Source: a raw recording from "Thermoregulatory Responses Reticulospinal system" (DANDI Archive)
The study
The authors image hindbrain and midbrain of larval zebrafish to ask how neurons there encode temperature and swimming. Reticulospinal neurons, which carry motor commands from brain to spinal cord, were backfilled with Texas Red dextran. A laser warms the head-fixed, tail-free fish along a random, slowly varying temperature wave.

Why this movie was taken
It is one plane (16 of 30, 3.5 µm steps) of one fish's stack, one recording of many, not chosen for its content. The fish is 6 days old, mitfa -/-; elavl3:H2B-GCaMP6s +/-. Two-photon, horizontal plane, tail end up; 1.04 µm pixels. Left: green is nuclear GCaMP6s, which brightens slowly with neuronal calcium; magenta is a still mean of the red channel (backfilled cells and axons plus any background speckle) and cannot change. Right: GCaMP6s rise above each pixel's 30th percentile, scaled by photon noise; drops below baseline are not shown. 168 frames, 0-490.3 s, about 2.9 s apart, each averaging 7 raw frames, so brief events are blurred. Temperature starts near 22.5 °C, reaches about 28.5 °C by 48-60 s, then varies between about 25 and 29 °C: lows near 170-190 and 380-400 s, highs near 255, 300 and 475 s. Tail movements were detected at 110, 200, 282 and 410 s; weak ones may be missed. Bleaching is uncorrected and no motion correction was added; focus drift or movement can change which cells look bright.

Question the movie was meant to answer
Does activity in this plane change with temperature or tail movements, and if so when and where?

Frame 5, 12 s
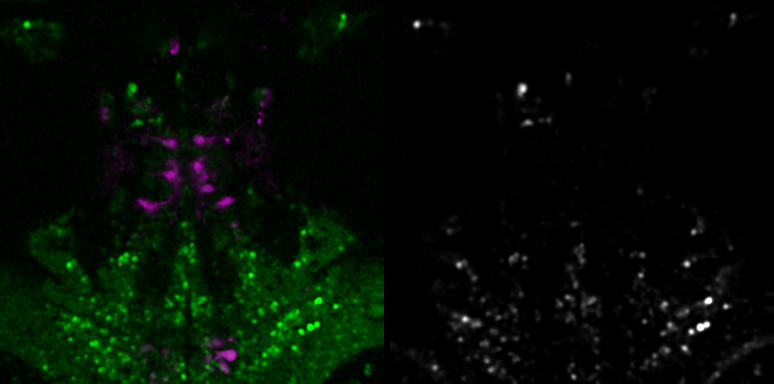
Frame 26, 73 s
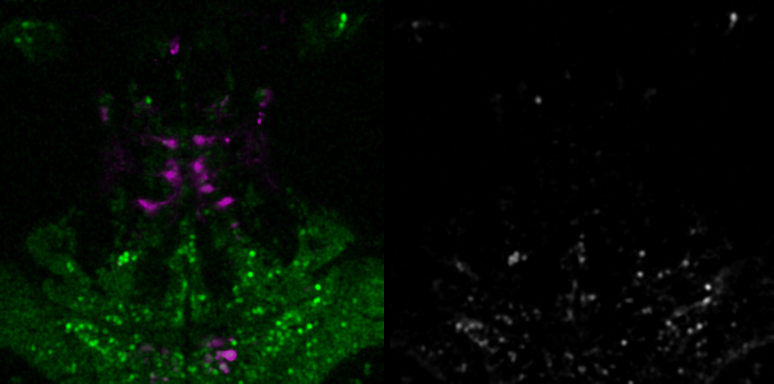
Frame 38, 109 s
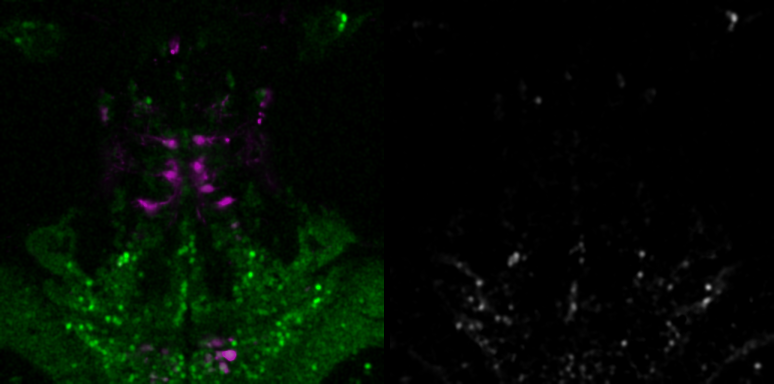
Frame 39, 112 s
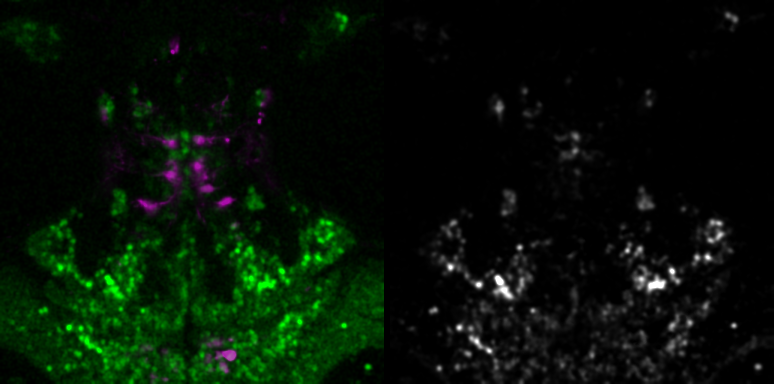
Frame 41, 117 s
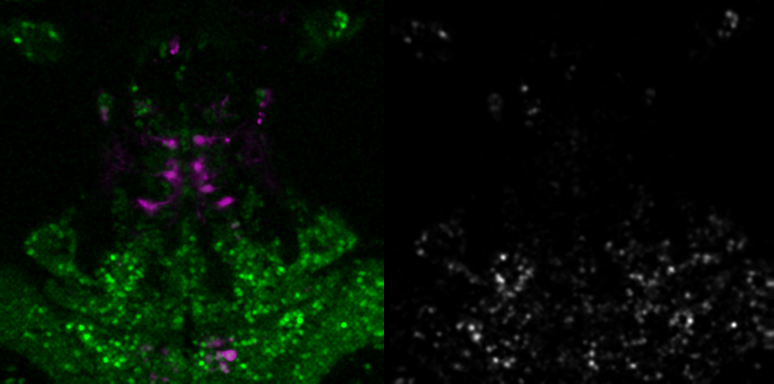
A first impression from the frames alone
A single neuron is bright in two warming phases and dim in between: candidate warming-rate cell. Seen: a nucleus at nearly the same place in the corner is bright at 12, 26, 41 and 56 s, fades by about 68-82 s, is not prominent at 97-194 s, then is bright again at 208-250 s and weak at 255 s. From the background: these windows match the steep initial warming and the rise from the 170-190 s trough to the 255 s peak, and both end as temperature flattens. The notes used its fade at the peak to argue against warmth coding, but that fade is what a neuron responding to temperature change, not level, would show. Confound: both windows also follow a movement (probable one before 0 s, logged swim at 200 s), so a long post-movement state fits too. The swim at 110 s was not followed by a comparable bout. Inference from two episodes in one cell; focus was unstable early.

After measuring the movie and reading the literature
Corner neuron does not simply track warming rate
What looked like one brain cell lighting up twice during warming is three neighbouring cells active at different times, and the main one also brightened once while the fish cooled, so its activity does not simply follow the speed of warming; what does drive it is untested.

First, what could not be tested: the same cell in adjacent planes or other fish, and its response to warming after 282 s, because the plane drifted. The cause of its activity is therefore unproven.

A nucleus bright during warming and dark when temperature flattens would be a candidate for sensing warming rate. The corner, however, holds three nuclei. At 12 and 26 s the bright one is A; at 41 and 56 s it is B, about 7 px away; C flashes alone at 70 s and dominates at 235-238 s. A and B appear side by side in several frames, so drift is not turning one into the other. B at 41-56 s and 206-250 s is probably one cell. The second episode is real: it climbs to 0.95 while focus and background stay nearly steady. The earlier flicker may be partly focus jitter. The reported silence between episodes is wrong: B is active at 112-132 and 182 s, A at 106 and 135 s.

Of eight B events, three began in clear warming, one at near-flat temperature and four during flat or falling temperature, though only one of those four lasts more than a frame. During that one the fish cooled while B rose from 0.19 to 0.56. B averaged 0.25 in the steepest warming and 0.60 at half that rate. The 203 s event began just after a swim, before temperature climbed.

Some evidence goes the other way. After the first ramp B correlates with warming rate (r = 0.66-0.70, shift p = 0.026-0.033), better than with swims alone. But the cell was picked for that overlap, six of 569 nuclei pass the same threshold as often as with shifted waves, and the fit fails on earlier frames.

The test can find warming-rate neurons: three of five other fish show them above both nulls.

For B, a variable post-swim elevation, perhaps enlarged by warming, is my leading guess at 45%. B rose after both swims before the drift (pair p = 0.003 over 30 s), but the 110 s rise alone is ordinary, shorter windows weaken the result, no rise followed the 282 s swim, and the 182 s event has no swim. Chance remains about 30%.

The source paper, PMC10310322, already reports hindbrain heating-rate neurons and neurons mixing temperature with swimming. A confirmed case would be one more member of a known class.

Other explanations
1. Pure warming-rate neuron (about 15%). For: over 62-279 s B correlates 0.66-0.70 with smoothed positive dT/dt, shift p = 0.026 (deblended) or 0.033 (aperture); other fish's waves give -0.11 to 0.30; rank 2 of 569 nuclei. In that window warming alone (R² 0.44) beats swim alone (0.36). Against: with the first ramp included p = 0.09-0.11. B rises 0.19 to 0.56 while temperature falls from 27.4 to 25.9 °C. Mean B is 0.25 in the steepest warming (0.117 °C/s), 0.60 at half that rate and 0.27 in cooling. A slope fitted on frames 61-96 gives r = -0.20 on frames 23-60. In this plane 0.0105 of 569 nuclei (6) exceed r = 0.5, against 0.0102 for rolled waves and up to 0.0949 for another fish's wave, so one good fit is expected by selection.

2. Temperature acceleration, onset of warming or end of cooling. Tested because the source paper has such cells: r = -0.08 to -0.04, p above 0.6. Not supported.

3. Spontaneous or unrecorded drive coinciding by chance (about 30%). Eight events and two or three swims cannot exclude it.

4. Focus, motion or averaging only (about 10%). For: A drops 0.92 to 0.15 in 3 s, faster than nuclear GCaMP6s should decay (inference), while the focus proxy jitters 0.87-0.97 in the first 60 s; B correlates 0.65 with that proxy in frames 68-90; 50 of 569 nuclei brighten at the 200 s swim (control median 15, but maximum 65). So part of the early flicker may be focus. Against: at 203-252 s the proxy stays 0.961-0.985 and neighbouring background 0.099-0.127, too stable for 0 to 0.95. The movie is a seven-frame average with no projection, which can blur onset by 2.9 s but not create a 50 s event.

5. Bleed from neighbours (shown, contributes). C supplies 235-238 s; A most of the 12 and 26 s signal.

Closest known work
- PMC10310322 (nearest; opened in passages): same dataset. Same: heating-rate neurons in hindbrain, and neurons combining temperature with swim starts. Differs: classes over many fish, fitted by networks with a 10 s history; no single corner nucleus, and no tens-of-seconds post-swim elevation in the passages read. Left as new: only the unproven possibility of such a slow elevation in one nucleus.
- PMC12151342 (opened in passages): reuses those mixed-selectivity neurons and shows swim initiation depends on the temperature derivative. Differs: behaviour plus modelled activity, no new imaging of this region seen.
- Haesemeyer et al. 2018: cited in PMC10310322 for neurons computing rate of temperature change. Not found in the search, not opened.

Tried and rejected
- Tests that could not be run: adjacent planes of this fish (not available), the same cell in other fish, and B after 282 s (drift).
- First registration attempt failed on a library argument; replaced by windowed cross-correlation.
- Left corner: one nucleus near (69, 264) stays visible in many frames and does not match the windows by eye; not traced.
- Positive control for the warming-rate test: fractions of nuclei with r > 0.5 versus rolled-wave 95th percentile, full recording: fish 05 0.0857 of 560 vs 0.0071, fish 06 0.0457 of 679 vs 0.0113, fish 01 0.0218 of 504 vs 0.004. Not above: fish 03 0.0357 of 588 vs 0.0408, fish 04 0.0048 of 623 vs 0.0193. In fish 05 warming and swims themselves correlate 0.44, so some of its nuclei may be swim-related. Lateral nuclei qualifying: 4 of 85, 5 of 101, 2 of 54.
- Nucleus A as a warming-rate cell: r = 0.55 over frames 2-96, but other fish's waves give 0.27-0.45 because all share the starting ramp; 0.29 (p = 0.079) after the ramp.
- Acceleration regressor: no fit.
- Search for swim-linked activity lasting tens of seconds in this region: nothing close in the titles and openings returned.

